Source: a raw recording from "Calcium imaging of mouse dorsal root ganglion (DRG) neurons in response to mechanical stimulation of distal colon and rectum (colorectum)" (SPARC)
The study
The authors harvest mouse colorectum with its spinal nerves and DRGs still connected, keep them in warm Krebs solution, stimulate the colorectum mechanically (distension, mucosal shear) and then chemically, and image the ganglia to find which neurons respond and where they lie.

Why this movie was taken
It is one of many recordings collected to survey colorectal sensory neurons across mice and spinal levels, not chosen for what it shows. It films the T13 ganglion of a 16.7-week female (saline group, not explained further) by widefield microscopy. VGLUT2 neurons express GCaMP6f (brighter when calcium rises). The stimulus, read from the file name, is fluid flow along the colorectal lining; the record gives 20-30 ml/min for shear. Onset time is not recorded. Only a small share of the neurons serve the colon. Top: fluorescence, reduced in size. Bottom: same field, aligned, rise over baseline relative to surroundings (black none, white 4%), lightly smoothed; it hides field-wide changes, and focus shifts, movement, debris or dust can light it up. 175 frames, 0 to 34.8 s, about 0.2 s apart, one kept in 12, so brief events can be missed. Scale not recorded.

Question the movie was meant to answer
Do any neurons in this ganglion change calcium during colorectal mucosal shear, and if so, which and when?

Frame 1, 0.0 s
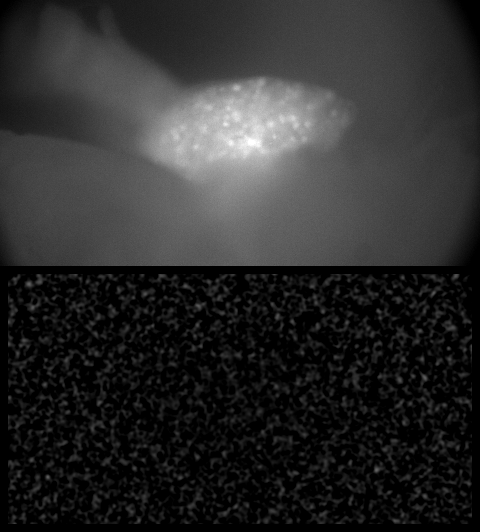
The ganglion holds the cell bodies of spinal sensory neurons, each with one axon that splits into a peripheral branch to its target and a central branch to the spinal cord. A few of these T13 neurons should innervate the colorectum, probably through the lumbar splanchnic nerve; most serve other tissues. When flow shears the mucosa, mechanosensitive endings may depolarise and send spikes past the ganglion. From work on other sensory neurons, spikes that invade the soma open voltage-gated calcium channels, and GCaMP6f brightens within a fraction of a second and fades more slowly. The experiment therefore uses somatic calcium to find which neurons the gut stimulus drives.

The ganglion is now apparently at rest. Dozens of VGLUT2 somata stand out as bright spots in the spindle-shaped ganglion, over a haze from out-of-focus cells, and a dimmer tissue band leaving one end is probably its nerve or root. Their unequal brightness need not mean unequal firing, since GCaMP6f level, depth and resting calcium all contribute. The change map has only weak speckle, no stronger over the ganglion than over cell-free surroundings, so no neuron stands out above baseline. Steady firing already included in the baseline would not show, and whether flow has begun is unknown.

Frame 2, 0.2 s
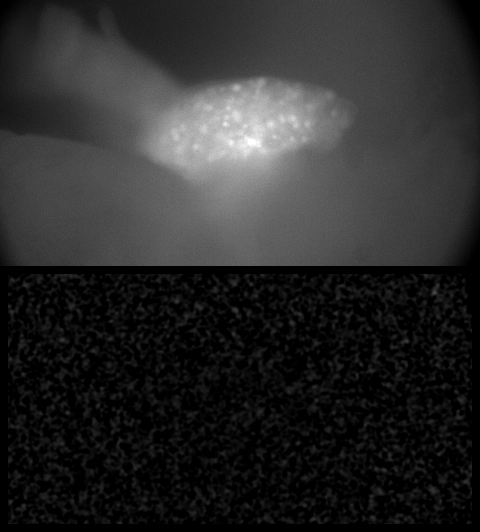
The ganglion's neurons stay at rest across this first 0.2 s: no VGLUT2 soma raises its calcium detectably above baseline, and the same cell bodies keep the same relative GCaMP6f brightness. The change map holds only faint speckle that rearranges between the two moments and covers cell-free surroundings as much as the ganglion. It is slightly weaker than before, which reflects noise rather than neurons falling silent.

A burst of spikes invading a soma should begin to lift GCaMP6f within about this interval, so no neuron in focus appears to have just started firing strongly. One or two isolated spikes could still go unseen, because in widefield the haze from deeper cells dilutes a small rise in any one soma. The silence fits flow not yet having reached the mucosa, but equally fits the few colorectal neurons here being insensitive to shear.

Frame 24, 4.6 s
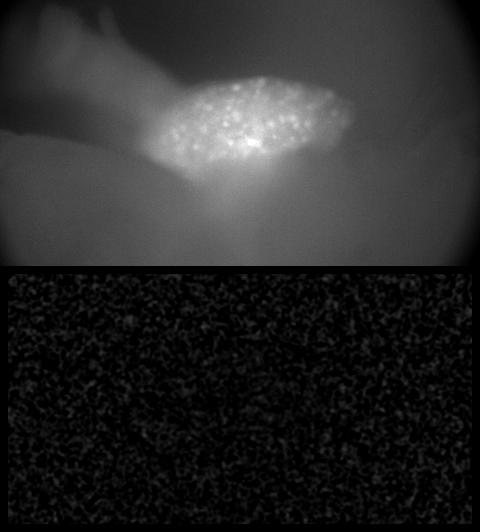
The ganglion stays quiet through 4.6 s, with no VGLUT2 soma in focus showing a calcium rise that stands out and persists. The change map's faint speckle reshuffles from moment to moment and is no stronger over the cell bodies than over cell-free surroundings, while the GCaMP6f-bright somata keep their places and relative brightness.

Several seconds of silence say more than the first 0.2 s did. A neuron that began firing repeatedly would probably have accumulated somatic calcium and stayed bright over many frames, so sustained new firing strong enough to show is unlikely in the visible cells. Isolated spikes, or a brief burst at the onset of flow, could still be missed. Low spontaneous activity is also usual for uninjured DRG neurons, whose spikes mostly arise at their peripheral endings. Because flow onset is unknown, this stretch could be a pre-stimulus baseline or an early lack of response to shear.

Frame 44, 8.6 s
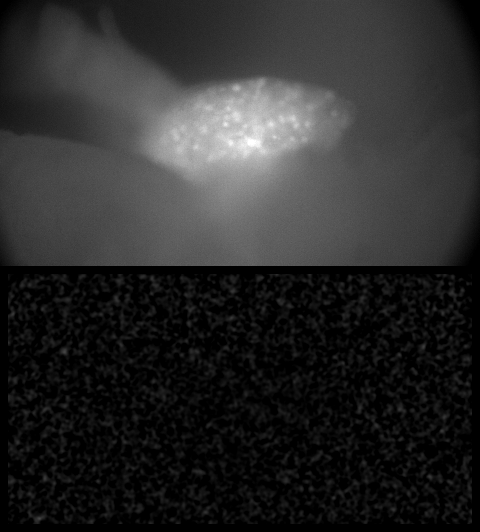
The ganglion remains quiet from 4.6 to 8.6 s. No VGLUT2 soma in focus develops a calcium rise that lasts from one moment to the next, and the change map keeps only shifting speckle, no stronger over the cell bodies than over cell-free surroundings.

This longer silence also argues against a response that builds up gradually in any visible cell. Shear could excite endings directly through mechanically gated channels, or more slowly if the epithelium releases mediators such as serotonin or ATP, as shown in other gut preparations. Either route would have to drive enough spikes into the soma to be seen here, and neither has done so yet. DRG somata receive essentially no synaptic input, so a few active colorectal neurons would be expected to appear as isolated cells, not as a spreading wave. With flow onset still unknown, this quiet cannot be called insensitivity to shear.

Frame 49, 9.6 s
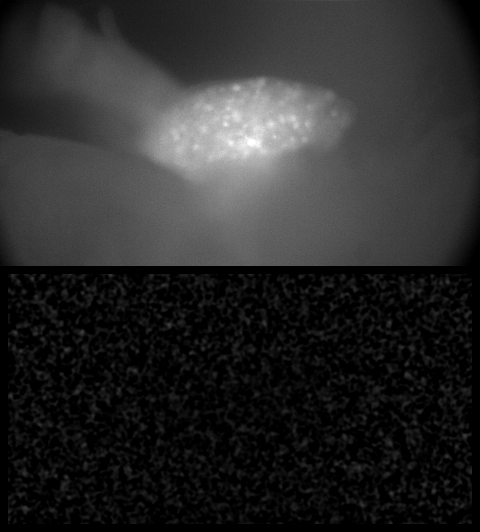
The ganglion stays at rest from 8.6 to 9.6 s. No VGLUT2 soma raises its calcium above the noise, and the GCaMP6f-bright cell bodies keep their relative brightness. The speckle is fainter over the ganglion than over the dim tissue around it, as expected where more light is collected and relative noise is lower. A rise of two percent or more that spans an in-focus soma and fades over about 0.7 s or longer should therefore show; one of one percent usually would not. This silence is thus more informative for the visible neurons than for deeper ones buried in haze.

In mouse lumbosacral DRG somata, GCaMP6f takes one to two seconds to return to baseline after a spike (PMC6513768), so a strong burst would probably have left a trace in several neighbouring samples. What remains possible is sparse firing that adds little calcium, or activity in axons that barely invades the soma. Whether shear has begun is still unknown.

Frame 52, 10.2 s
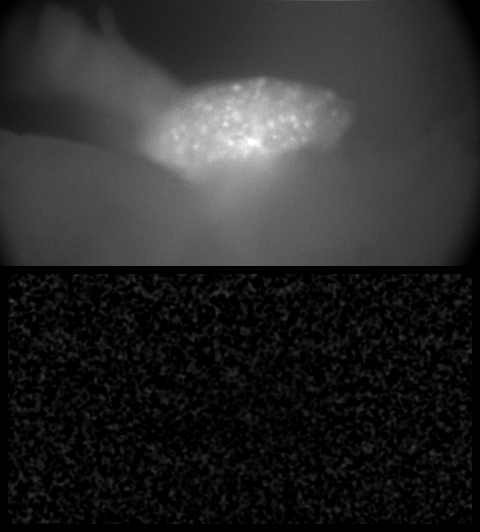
Most of the ganglion stays at rest from 9.6 to 10.2 s, and the GCaMP6f-bright cell bodies keep their relative brightness. At 10.2 s one soma-sized spot in the central part, beside a VGLUT2 soma, is a little brighter than before, by less than half a percent. So small a rise lies within the noise and cannot yet mark a responding neuron.

Silence would not be surprising at this spinal level even with flow running. In mouse colon, afferents driven by light mucosal stroking make up only about 4% of mechanosensitive fibres in the splanchnic pathway but about 25% in the pelvic pathway, whose cell bodies lie in lumbosacral ganglia, and fibres sensitive to both stretch and stroking are found only in the pelvic pathway (PMC6288476). The few colorectal neurons in T13 may therefore be mostly high-threshold types that need firmer stimuli. That is only a guess here, because the flow may not have started and the colorectal cells cannot be identified from this recording alone.

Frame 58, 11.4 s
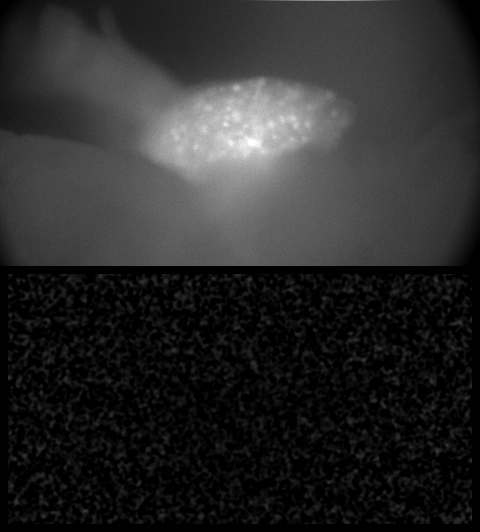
Most of the ganglion stays at rest from 10.2 to 11.4 s, but two soma-sized spots in its central part may show very weak calcium transients, one after the other. The first, beside a VGLUT2 soma, is clearest at 10.4 to 10.6 s, reaches about 0.7%, and lasts until about 11.2 s. The second, a couple of soma widths away, grows as the first fades and peaks near 11.2 s at a similar size. Neither spot moves.

If neuronal, each could be a deeper, out-of-focus soma whose response is diluted by haze. A focused soma should do more, since one spike in lumbosacral DRG neurons usually raises GCaMP6f by over 3% (PMC6513768). Both are doubtful: brief dips just as deep occur elsewhere in the ganglion, and calcium bursts would not cause those. The ganglion did not shift measurably at this time, so movement of the whole tissue is an unlikely cause. No neuron shows strong or sustained firing, and with flow onset unknown these flickers cannot be tied to shear.

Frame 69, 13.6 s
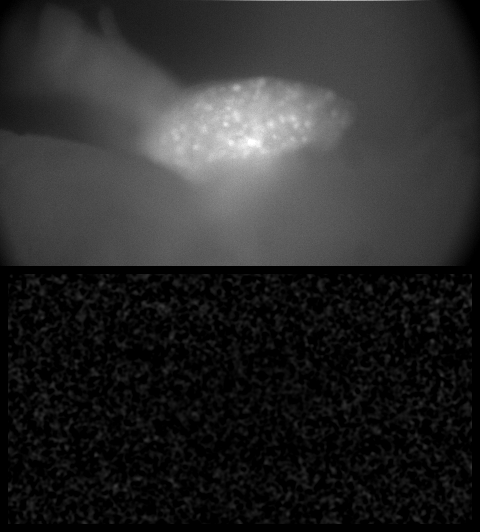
The ganglion returns to rest between 11.4 and 13.6 s. The second of the two weak central spots fades by about 11.6 s, and neither then brightens clearly again. No VGLUT2 soma holds a calcium rise above the shifting speckle, and the GCaMP6f-bright cell bodies keep their relative brightness.

That lack of recurrence weakens the case that either spot marks a neuron that had entered ongoing firing, which would be expected to refresh somatic calcium before GCaMP6f faded. It does not rule out a single brief burst: mucosal afferents of the mouse colon are usually silent at rest and answer light stroking with only a short burst (PMC6288476). A one-off noise fluctuation explains each flicker equally well, so both remain unconfirmed. With flow onset unknown, neither the flickers nor the quiet after them can be read as a response, or a failure to respond, to shear.

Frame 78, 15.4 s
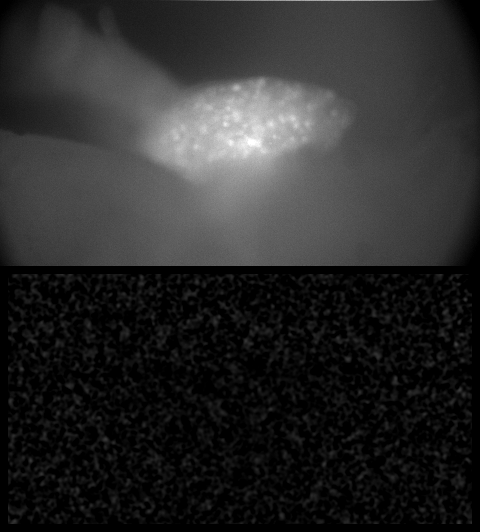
The ganglion stays at rest from 13.6 to 15.4 s. No VGLUT2 soma holds a calcium rise above the reshuffling speckle, which remains no stronger over the cell bodies than over cell-free surroundings, and the GCaMP6f-bright neurons keep their relative brightness. The central candidate from about 10.4 s has still not visibly recurred, roughly five seconds on, so repeated bursting strong enough to show now looks unlikely in that cell.

Somatic silence need not mean a silent axon. In other DRG preparations, spikes travelling from the periphery can pass the axon's T-shaped branch point toward the spinal cord while invading the soma only partly, and low-rate firing may add too little calcium to show through widefield haze. A few weakly driven colorectal afferents could therefore still go unseen, but this movie gives no sign of them, and flow onset remains unknown.

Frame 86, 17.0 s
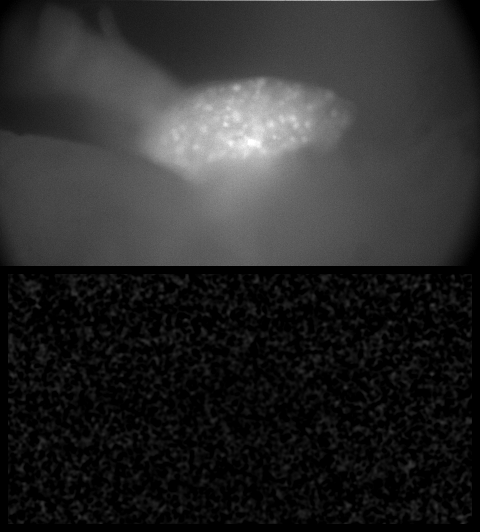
The ganglion stays at rest from 15.4 to 17.0 s. No VGLUT2 soma holds a calcium rise above the speckle, the GCaMP6f-bright cell bodies keep their relative brightness, and the central candidate from about 10.4 s does not visibly recur.

The only patch that seems to keep its place, very faintly at 16.8 and 17.0 s, lies well outside the ganglion where no cell bodies are seen, so it is probably noise or drifting material rather than a neuron. It bears on the earlier candidate: if a patch this weak can last across neighbouring moments without a soma beneath it, brief persistence alone is poor evidence of firing, and the 10.4 s flicker becomes less convincing as a calcium transient.

About half the recording has now passed without a clear responder. Flow onset is still unknown, so this remains either baseline or a lack of detectable drive from shear.

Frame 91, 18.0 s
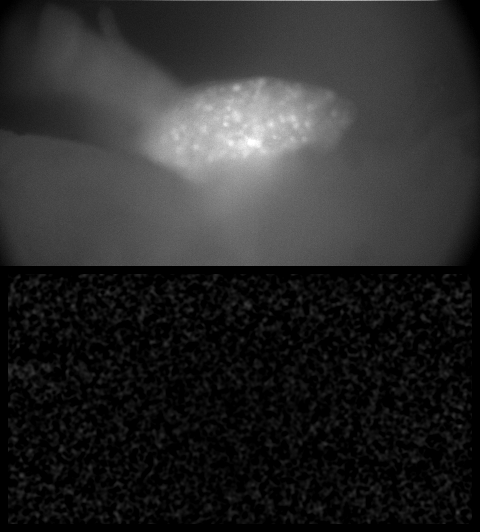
The ganglion stays at rest from 17.0 to 18.0 s. No VGLUT2 soma holds a calcium rise above the reshuffling speckle, and the GCaMP6f-bright cell bodies keep their relative brightness. The central candidate from about 10.4 s again does not visibly recur.

The only change that seems to persist is a very faint, elongated band from about 17.6 to 18.0 s. It lies far from the ganglion, in the dark gap between the probable nerve or root and the neighbouring tissue, where no cell bodies are seen. Axons there could in principle carry a calcium signal, but a broad, weak band across a gap more likely comes from slight movement or a focus change of the nearby tissue. Flow through the attached colorectum could tug on the preparation, but so could bath perfusion, so the band cannot date shear onset. Any such movement has not been accompanied by visible firing in the somata.

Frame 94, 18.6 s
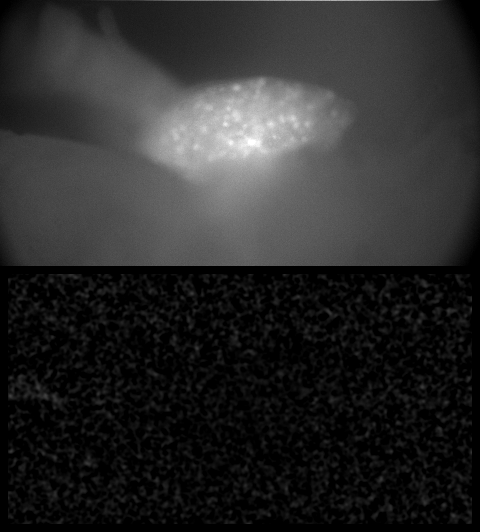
The ganglion stays at rest from 18.0 to 18.6 s: no VGLUT2 soma holds a calcium rise above the reshuffling speckle, and the central candidate does not visibly recur.

The faint band noted in the gap between the probable nerve or root and the neighbouring tissue persists and strengthens slightly. It also shifts sideways, away from the nerve and toward that tissue's edge, within about half a second. This weakens an axonal explanation. Spikes run along fibres, and even slow unmyelinated axons, at roughly half a metre per second in other work, would carry a volley across this field far faster than the sampling interval. A calcium signal in axons should also stay within their bundle rather than leave it. The band is more likely out-of-focus material drifting in the Krebs solution or slight tissue movement. Either could follow bath perfusion or colorectal flow, so it still cannot date shear onset, and no visible soma responds alongside it.

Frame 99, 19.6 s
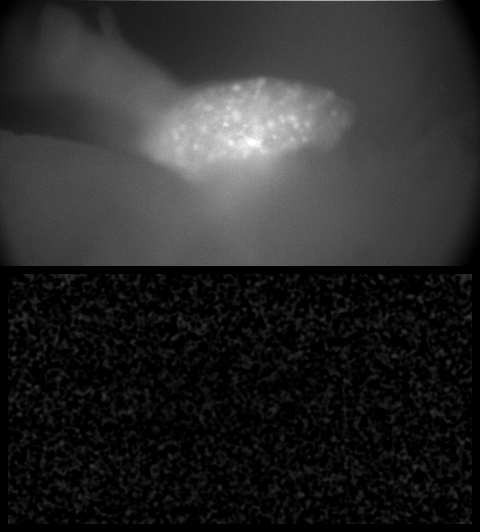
The ganglion stays at rest from 18.6 to 19.6 s. No VGLUT2 soma holds a calcium rise above the reshuffling speckle, the GCaMP6f-bright cell bodies keep their relative brightness, and the central candidates do not visibly recur.

The faint band beside the neighbouring tissue's edge weakens from 18.8 s and is lost in the speckle by 19.2 s, having lasted about one and a half seconds. It fades within about half a second, faster than the one to two seconds GCaMP6f takes to settle in DRG somata after a spike (PMC6513768), though axons might clear calcium differently. Its place outside the ganglion and its earlier sideways shift remain the stronger evidence against axonal firing. Its disappearance suits material drifting through, or nearby tissue that moved briefly and settled back, better than a lasting focus change. No somatic rise follows in the ganglion, so the band gives no evidence of shear-driven firing, and flow onset remains unknown.

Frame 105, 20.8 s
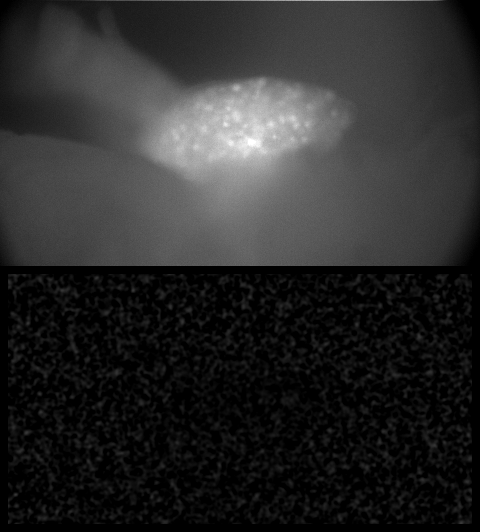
The ganglion stays essentially at rest from 19.6 to 20.8 s. No VGLUT2 soma holds a calcium rise above the reshuffling speckle, and the GCaMP6f-bright cell bodies keep their relative brightness. The band beside the neighbouring tissue does not return, which fits a passing disturbance.

One spot deserves watching. At 20.8 s a very faint, smooth patch lies among the somata in the half of the ganglion farther from the probable nerve or root. It is barely above the noise, and I cannot follow it convincingly through the preceding moments, so it is not yet an event. If a neuron there has begun to fire, GCaMP6f should brighten further or at least persist over the next few tenths of a second, in a soma-sized area. Noise would reshuffle at once, while slight movement would more likely alter several neighbouring cell edges together. Flow onset is still unknown.

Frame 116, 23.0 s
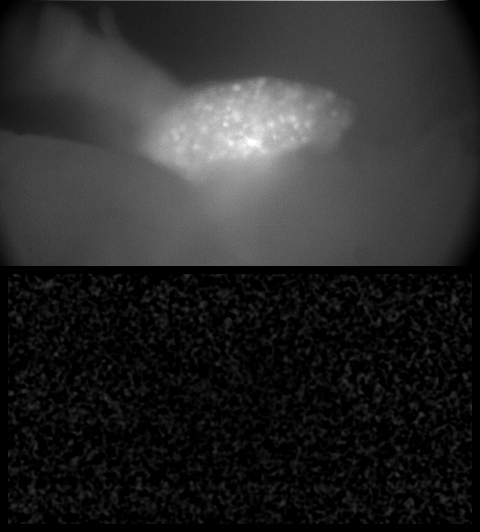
The ganglion remains at rest from 20.8 to 23.0 s. The faint patch among its somata never develops: the site wavers at about 0.3% or less until about 22 s without leaving the noise. A neuron that had begun sustained firing should have driven GCaMP6f well above this level, so noise explains the patch better, though a weak response in a deep cell cannot be excluded. No other VGLUT2 soma holds a rise.

Outside the ganglion, the gap between the probable nerve or root and the neighbouring tissue also stays quiet. The brief specks there are no stronger than at most other times, so the earlier drifting disturbance has not returned. Whatever passed or moved there, from bath perfusion, gut motion or flow through the colorectum, has had no visible counterpart in the somata and does not reveal shear onset.

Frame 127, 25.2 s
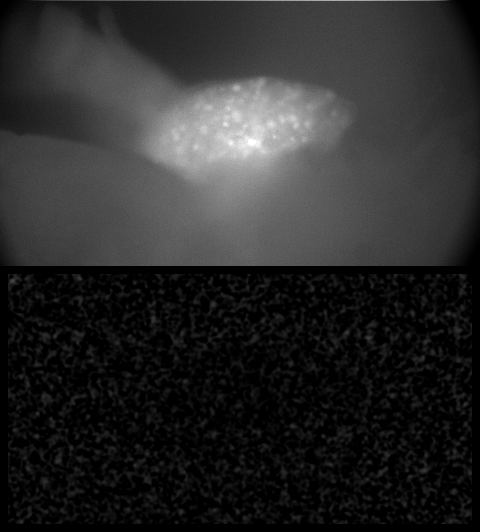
The ganglion stays at rest from 23.0 to 25.2 s. No VGLUT2 soma holds a calcium rise above the reshuffling speckle, and the GCaMP6f-bright cell bodies keep their relative brightness. None of the earlier candidates among the somata visibly recurs.

No cluster of adjacent neurons brightens together. In injured or inflamed DRGs, gap junctions involving satellite glia can let neighbouring neurons activate together, so a few driven cells could recruit others. This movie shows no sign of such coupling, though with no clear responder to start it, that is a weak test. Flow onset is still unknown, so continued quiet shows only that no strong, sustained firing has reached the visible somata.

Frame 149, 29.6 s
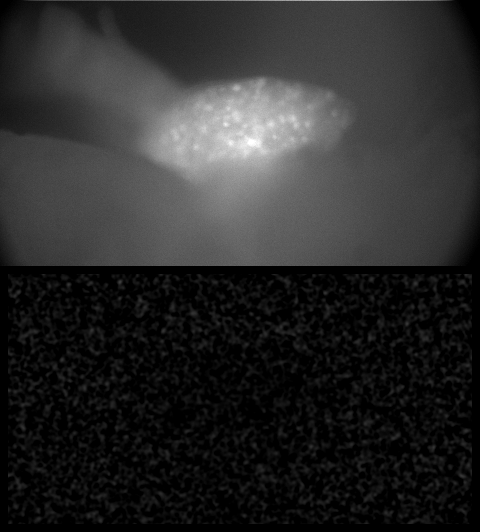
The ganglion stays at rest from 25.2 to 29.6 s. No VGLUT2 soma develops a calcium rise that holds its place, the GCaMP6f-bright cell bodies keep their relative brightness, and none of the earlier candidates recurs. The change map's speckle is weaker over the somata than over cell-free surroundings. A burst raising an in-focus soma by two or three percent should have stayed visible across several samples, so only weaker or deeper activity could have passed unseen.

No neuron responds clearly within this recording, so it carries no positive control of its own. A separate recording of this ganglion, probably during colorectal distension and at a slightly different focus, supplies a partial one: one soma there brightens by about 3% for some four seconds and a neighbour by about 2%, at separate times. If distension did cause this, these are probably colorectal neurons, and the path from gut to soma was conducting then. The matching places stay flat throughout the present shear recording. That would suit stretch-sensitive cells indifferent to shear, but flow onset is unknown and the order of the two recordings is not given.

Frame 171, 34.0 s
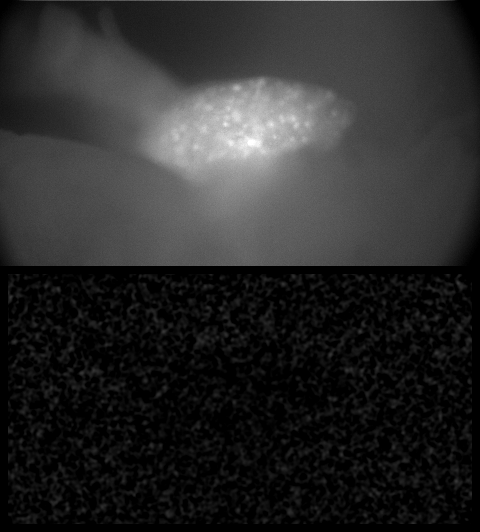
The ganglion stays at rest from 29.6 to 34.0 s. No VGLUT2 soma holds a calcium rise above the reshuffling speckle, the GCaMP6f-bright cell bodies keep their relative brightness, and none of the earlier candidates recurs. At 33.2 s any streak along the ganglion's margin is within the noise, so it marks neither a firing neuron nor a shift of the ganglion.

With under a second left, the movie offers no confirmed shear-responsive neuron in T13, only the two doubtful central flickers between about 10.2 and 11.4 s. The visible somata have shown no strong, sustained firing. If flow did run, the simplest guess is that few or no colorectal neurons among them were shear-sensitive, which would fit the rarity of mucosal afferents in the splanchnic pathway, or that they fired too sparsely to raise somatic calcium above the noise. Without an onset time, that remains unproven.

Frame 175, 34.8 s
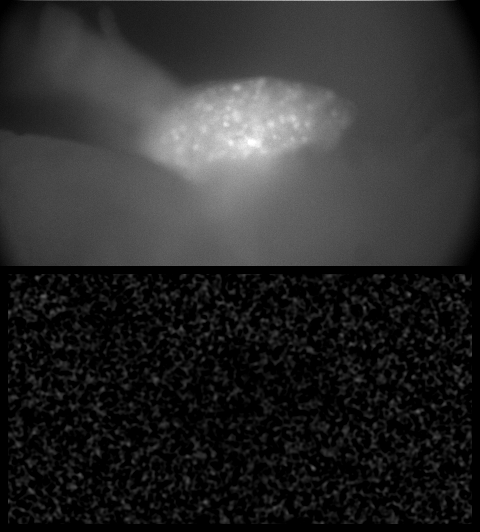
The ganglion ends the recording still at rest: from 34.0 to 34.8 s no VGLUT2 soma holds a calcium rise, and the GCaMP6f-bright cell bodies keep their relative brightness. The speckle strengthens at 34.8 s, but it does so across cell-free surroundings too and no more over the somata, so the neurons have not begun firing together. The last sample probably has fewer neighbours to smooth with, which could also explain the slightly stronger speckle at 0.0 s.

Over the whole movie, no neuron can be named as a shear responder. The two weak central flickers between about 10.2 and 11.4 s never visibly recurred and stay unconfirmed. Every visible soma dimmed slightly, by about 2% or less, and nearly in parallel, which suits mild bleaching and leaves their ranking unchanged. The in-focus neurons showed no strong, sustained new firing; sparse spikes giving rises near 1% or less, firing already in the baseline and activity in deep cells remain possible. Whether the few colorectal neurons expected here were insensitive to shear, too weakly driven, out of view or not yet stimulated cannot be decided without the flow onset.

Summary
The T13 ganglion houses sensory neuron cell bodies whose peripheral axons reach many tissues, a few probably the colorectum. If flow shears the mucosa enough to excite an ending, spikes travel up its axon. Those that invade the soma should open calcium channels and brighten GCaMP6f. From 0 to 34.8 s, dozens of VGLUT2 somata kept their relative brightness, and none showed a strong, sustained calcium rise. Two central spots may have risen in turn by about 0.7%, one at 10.2 to 11.2 s and a neighbour peaking near 11.2 s. Neither clearly recurred, and chance dips elsewhere were as deep, so both remain unconfirmed. A fainter patch at 20.8 s never left the noise. A band outside the ganglion, at about 17.6 to 19 s, shifted sideways, which suits drifting material or nearby tissue movement better than axonal calcium. The ganglion therefore stayed essentially at rest, with or without flow.

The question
The movie answers this only partly. No visible neuron can be named as a responder to mucosal shear: the change map shows only speckle over the somata, weaker there than over cell-free surroundings. The only dated candidates, at 10.2 to 11.4 s, are too weak to accept. A rise of 2% or more lasting about a second should have shown in an in-focus soma, so strong new firing there is unlikely. Weaker responses, firing included in the baseline and deep cells are not excluded. In a separate recording of this ganglion, probably during distension, two somata brightened by about 2 to 3%; the same places stayed flat here. This shows that calcium responses can be detected in this ganglion, but without flow onset the quiet does not prove insensitivity to shear. It would fit the rarity of mucosal afferents in the splanchnic pathway, about 4% of its mechanosensitive fibres (PMC6288476).

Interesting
1. The two weak central flickers could be brief bursts in neighbouring, out-of-focus neurons, perhaps rapidly adapting afferents. Confidence is low: each is smaller than the 3% or more that one spike usually gives in lumbosacral somata (PMC6513768). Extracting both traces from every original frame, refocusing deeper, and repeating timed flow would test it.

2. Two somata that brightened in the probable distension recording stayed flat here. They may be colorectal stretch-sensitive neurons indifferent to shear, or flow may have been absent or weak, or the small difference in focus may have hidden a response. Confidence is moderate that they can respond and low that shear fails to drive them. Alternating timed distension and flow at one focal plane would test it.

3. Resting GCaMP6f brightness differs between somata, with an especially bright group near one margin throughout. This could reflect expression, depth, cell overlap, resting calcium or steady firing. The pattern is clear; its cause is not. Optical sectioning, a calcium-independent reference, and blocking spikes with tetrodotoxin plus a NaV1.8 blocker could separate these.

